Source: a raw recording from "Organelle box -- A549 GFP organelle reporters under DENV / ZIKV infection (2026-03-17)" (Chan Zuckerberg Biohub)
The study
Live A549 human lung adenocarcinoma cells, each well carrying one GFP-tagged marker, were imaged in 3D every 6 hours on a spinning-disk confocal as uninfected controls or with dengue or Zika virus.

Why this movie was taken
It is one field of many in a survey of organelle markers under infection, not chosen for what it shows. It comes from well C4, given dengue virus; other C4 fields and uninfected fields (wells A4, B4) share its marker and display settings. Left: GFP-tagged SLC3A2, a plasma membrane marker, as a maximum projection that may not span the cells' whole depth (gamma 0.7, fixed contrast; the brightest parts can saturate). Right: label-free phase, one plane. Scale 0.353 µm per pixel. Five frames, at 0, 6, 12, 18 and 24 h after the first frame; filming began a few hours after virus was added, and neither the exact delay nor the dose is given. No channel reports which cells are infected. Cells can move, divide or detach unseen between frames. Bleaching, drift and focus are uncorrected.

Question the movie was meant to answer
Do the plasma membrane marker, cell shape or cell number change over 24 h in a dengue-treated well, and if so, how does this compare with uninfected wells?

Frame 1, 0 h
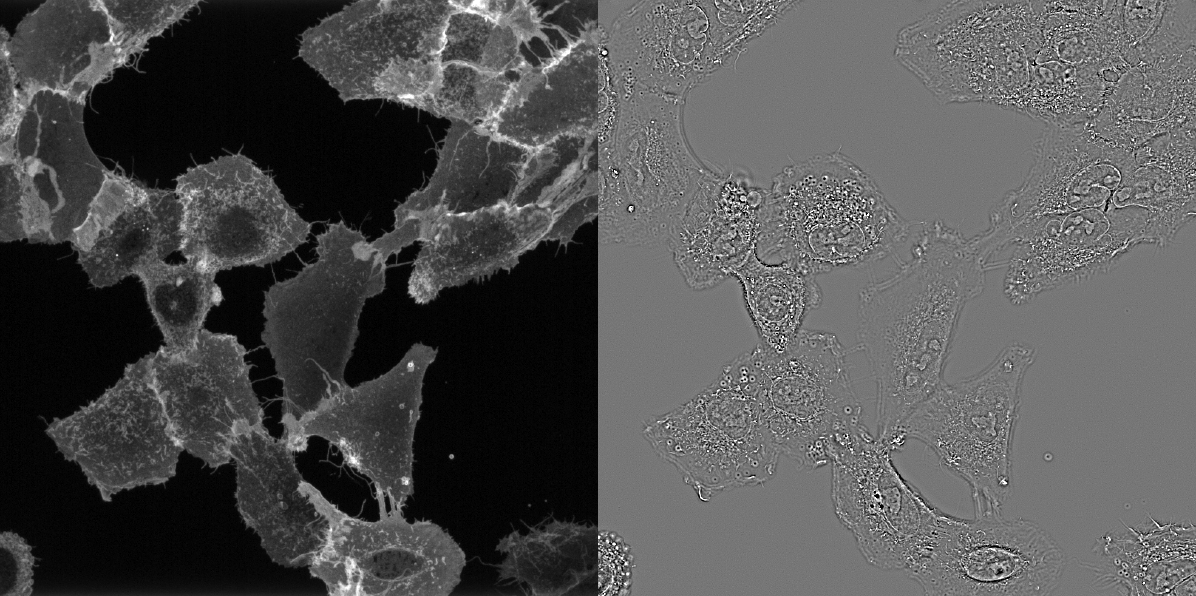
SLC3A2 (CD98 heavy chain) is a single-pass surface glycoprotein that pairs with light chains such as LAT1 to carry amino acids, and also binds β1 integrins, so its GFP tag outlines the membrane A549 cells use to feed, adhere and spread. Dengue virus is known to enter by endocytosis, replicate on ER membranes and leave through the secretory pathway. Any effect on this marker would therefore probably be indirect, through protein synthesis and trafficking, adhesion or cell death.

At this point the cells look like a healthy, subconfluent epithelial culture: most are flat and well spread, in loose islands with open substrate between them. SLC3A2 covers the surface, fine protrusions fringe many edges, and longer fibres bridge neighbours or probably mark where an edge has retracted. Contacts are brightest, as expected where two membranes overlap or stand upright, so this need not mean SLC3A2 is enriched there. The triangular cell carries small SLC3A2-lined rings, which could be endocytic vesicles or surface blebs; a similar ring lies free on the substrate, perhaps a shed vesicle.

Phase shows intact nuclei with nucleoli, and some cells packed with granules or vacuoles. Without an infection reporter or the uninfected wells, none of this can be assigned to dengue; this frame is the baseline, already hours after virus was added.

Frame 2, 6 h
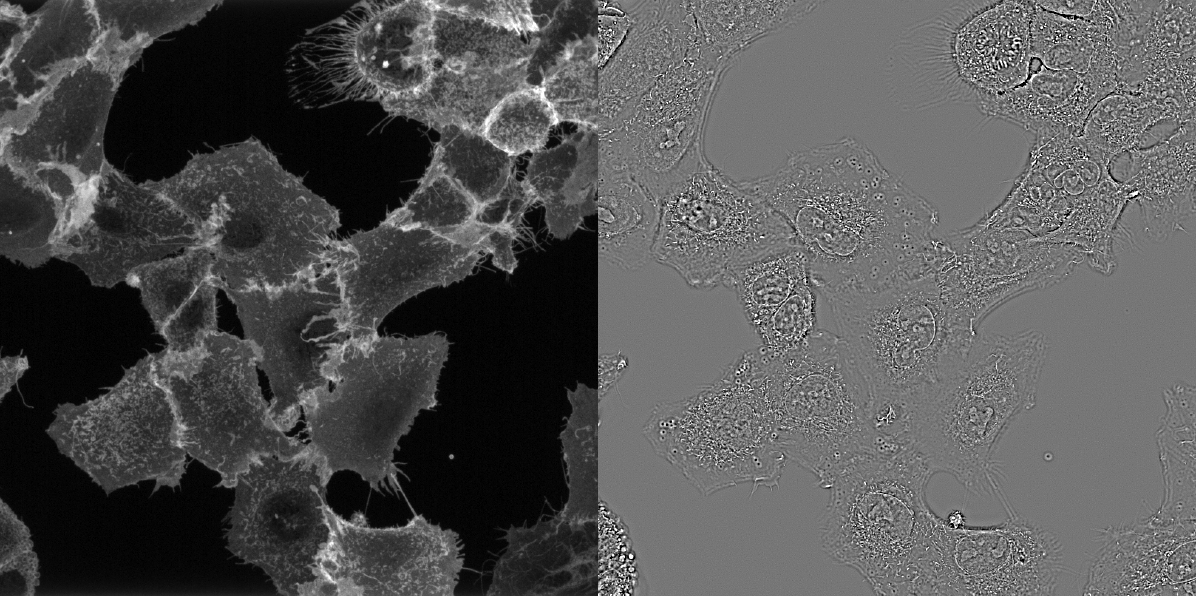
The cells are mainly spreading, joining up and dividing. The elongated central cell, linked to its neighbours at 0 h by thin fibres, now meets them along broad fronts where SLC3A2-lined fingers interdigitate or overlap. Such protrusions are typically actin-driven and help cells build contacts. The small cell linking the upper and lower groups is replaced by two compact cells with side-by-side nuclei and a new membrane line between them, most likely daughters, though that mitosis fell between frames.

At the tip of the upper island, a flat cell has pulled inward and rounded, and it is most likely in mitosis. Phase shows no nuclear outline or nucleoli in it, unlike its neighbours, but a rosette of short rods about 15 µm across, as expected of condensed chromosomes around a spindle seen end-on in prometaphase. Its fan of SLC3A2-lined retraction fibres marks the earlier footprint; in other epithelial cells such fibres hold the mitotic cell to the substrate and guide its daughters back into that footprint (PMC7614879).

The large upper cell has flattened and looks less granular, so its granules at 0 h need not signal progressive damage. SLC3A2 still covers the surface, with no general loss, and nothing here is specific to dengue.

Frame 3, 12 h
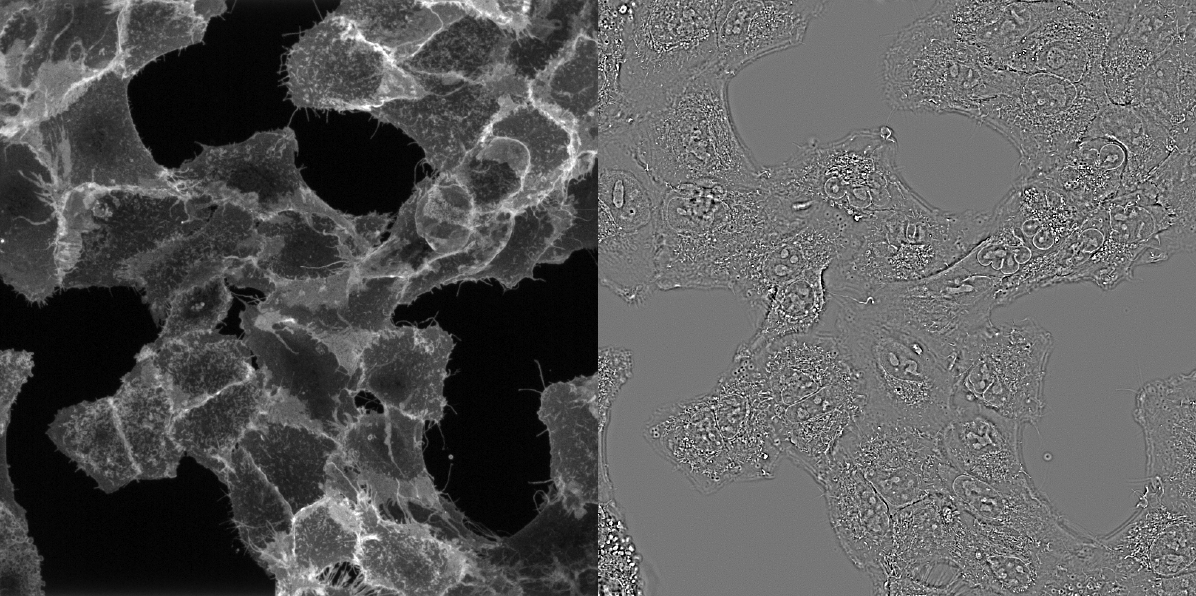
The culture is becoming more crowded, mainly through probable division plus spreading. In the lower-left island, two broad cells have given way to about four smaller ones separated by straight SLC3A2-lined contacts, a pattern that suggests both divided. The single cell facing the right-hand gap is likewise replaced by two stacked cells, though migration could contribute, since its mitosis was not caught. Below them, the opening once spanned by thin fibres is largely covered, and cells now reach toward the lower-right neighbour, probably by actin-driven lamellipodial extension.

Sharp-edged, evenly brighter patches where cells meet are probably lamellae sliding over one another: two membrane layers summed in projection rather than more SLC3A2 per cell. At the upper right, curved SLC3A2 outlines and a phase crescent around a small nucleus suggest a compact cell lying over or inside a neighbour.

The place of the cell that was rounded at 6 h, most likely in mitosis, is now occupied by flat, well-attached cells with intact nuclei, as expected if it divided and its daughters respread; which cells are the daughters cannot be told. Surface SLC3A2 persists, and there is no clear cell loss. Any dengue infection has not visibly stopped growth or adhesion here, but whether it slows them needs the uninfected wells.

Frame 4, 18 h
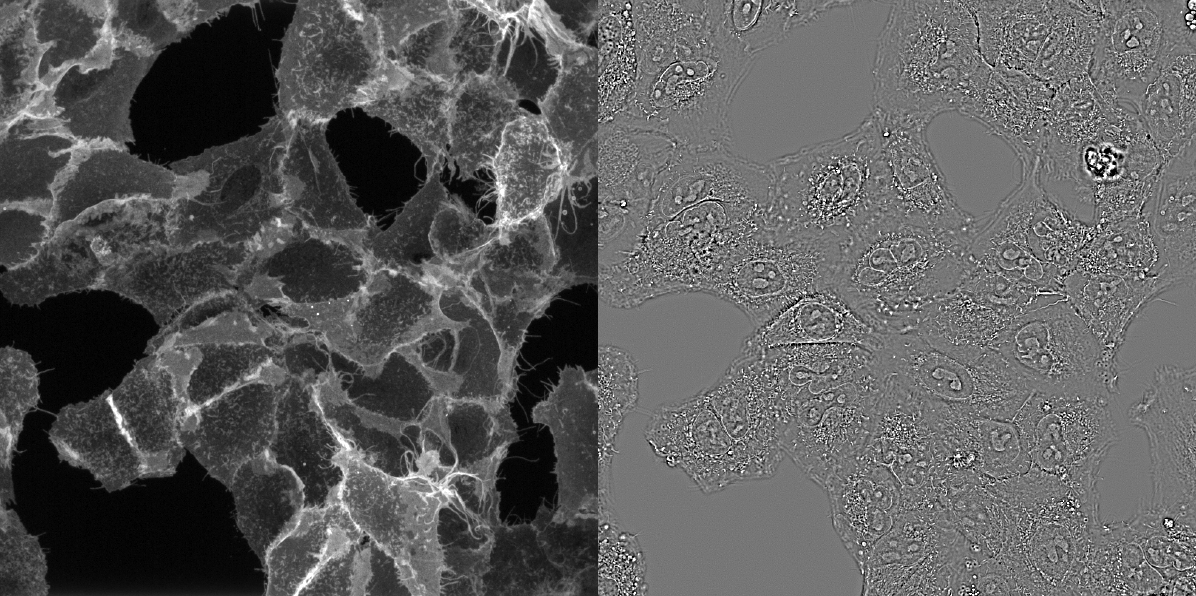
The island is now closing its gaps, mainly by collective spreading. Cells above and below the upper opening have met across it, splitting one space into two, and the right-hand margin has advanced into open substrate behind an edge fringed with fine protrusions. Broad brighter overlaps suggest that lamellae still slide over neighbours as cells crowd together. The contact between the lower-left pair is much brighter, probably because the two membranes now stand taller or overlap more, though local SLC3A2 accumulation is possible.

Some cells are also pulling back. Thick, curling SLC3A2-lined fibres lie over cells near the lower right and at the upper right, probably retraction fibres or intercellular bridges left as cells moved or rounded. Over the inner edge of a brightly marked, fibre-fringed cell at the right, phase shows a compact, refractile, granular body about 12 µm wide, with no SLC3A2 rim of its own in the projection. It sits where a compact cell overlapped a neighbour at 12 h, and is probably a dying cell or its remnant. A second, vesicle-filled body is cut off by the upper right edge of the field. So few bodies could reflect ordinary turnover as easily as dengue, and similar granular bodies occur in uninfected wells. Most cells remain flat with intact nuclei and surface SLC3A2, so no widespread cytopathic effect is visible.

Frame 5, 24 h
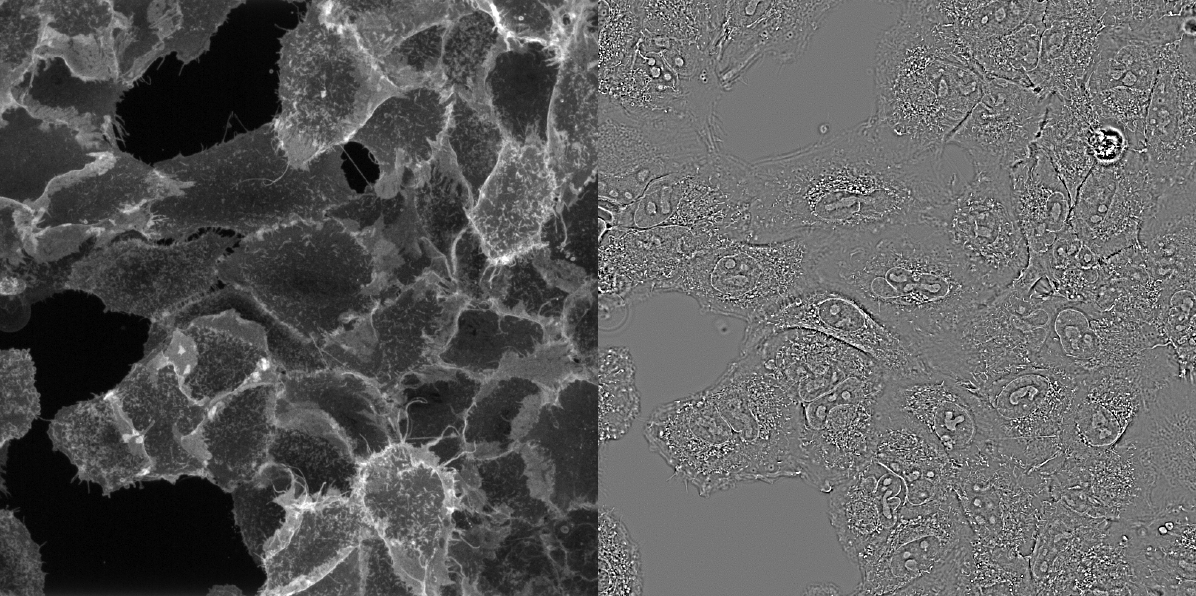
The island is now close to a continuous sheet on its right side: cells from the main group and the right-hand neighbour have met across the open substrate, and the upper opening has shrunk to a small hole crossed by one thin fibre. Spreading probably did most of this, with broad SLC3A2-lined overlaps where lamellae slide over neighbours. Closure is uneven: the left-hand gaps persist, and a narrow cleft now separates two cells there.

The lower-left pair's bright contact has become dimmer and irregular, favouring a passing change in membrane height or overlap over lasting SLC3A2 accumulation. The fibre-fringed cell at the right keeps a surface dense with microvillus-like protrusions, and phase shows a nucleus beneath it. The refractile body persists at its upper edge, probably debris on living cells.

Over 24 h, SLC3A2 stays on the surface while cells crowd together, without widespread death. Only the uninfected wells could reveal a subtler dengue effect.

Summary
SLC3A2 pairs with light chains to import amino acids and binds β1 integrins, so its GFP tag traces the membrane that A549 cells use to feed, adhere and spread. At 0 h, flat cells form loose islands, some joined only by thin fibres. By 6 h they meet along broad, interdigitating fronts, one small cell is replaced by a probable daughter pair, and an upper cell has rounded on retraction fibres with a rosette of what are most likely mitotic chromosomes. By 12 h flat cells occupy that site, and about four smaller cells share the footprint of two lower-left cells, so division probably drives much of the crowding. From 12 to 24 h, spreading closes most right-hand and upper gaps as lamellae appear to slide over neighbours, while left-hand gaps persist. A refractile body, probably a dying cell or debris, appears at 18 h and remains at 24 h. Throughout, most cells stay attached, with intact nuclei and surface SLC3A2.

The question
Partly. SLC3A2 stays at the surface in all five frames, with no general loss or internal accumulation: its median signal over cell-covered area ends within about 2% of its start, and its brightening at contacts is local, probably from membrane overlap or height. Cells become crowded and mutually overlapping; they cover 53% of the field at 0 h and 85% at 24 h, and visible nuclei rise from roughly 25 to just over 40, most convincingly between 0 and 12 h, though migration into the field may contribute. Uninfected wells look much the same. Three uninfected fields rose from 44 to 73%, 41 to 89% and 70 to 95% cover, and two of them roughly doubled their nuclei, from about 20 to over 40; two other fields of this dengue well reached about 95%. Median SLC3A2 rose 4 to 22% in the uninfected fields and 2 to 15% in the dengue fields, overlapping ranges. Granular refractile bodies occur in both. So no dengue effect on marker, shape or number is visible here. A modest slowing or a small change in SLC3A2 cannot be excluded: infected cells are unmarked, only one dengue well was compared, starting densities differ, counts are approximate, and filming began after exposure.

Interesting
1. The lower-left island keeps nearly the same outer edge for 24 h although both its cells appear to divide within it by 12 h, while right-hand edges advance. In other epithelial cells, retraction fibres and lasting adhesions guide daughters back into the mother's footprint (PMC7614879); the same may hold here. The pattern is clear; the cause is a guess. Test with paxillin imaging and integrin-β1 blockade.

2. The lower-left contact brightens at 18 h and becomes dimmer and irregular by 24 h. Membranes may have stood taller briefly, or SLC3A2 may have gathered there. The change is clear and geometry more likely. Test with z-stacks, a second membrane dye and FRAP.

3. At 12 h, curved SLC3A2 outlines and a phase crescent at the upper right suggest one compact cell over or inside another; the refractile body appears at the same place at 18 h, without an SLC3A2 rim of its own. Cell-in-cell engulfment followed by death is possible, but overlap, or death of an unrelated cell, is as plausible; confidence is low. Test with minute-scale 3D imaging, a death dye, and viral antigen staining in both infected and uninfected wells.

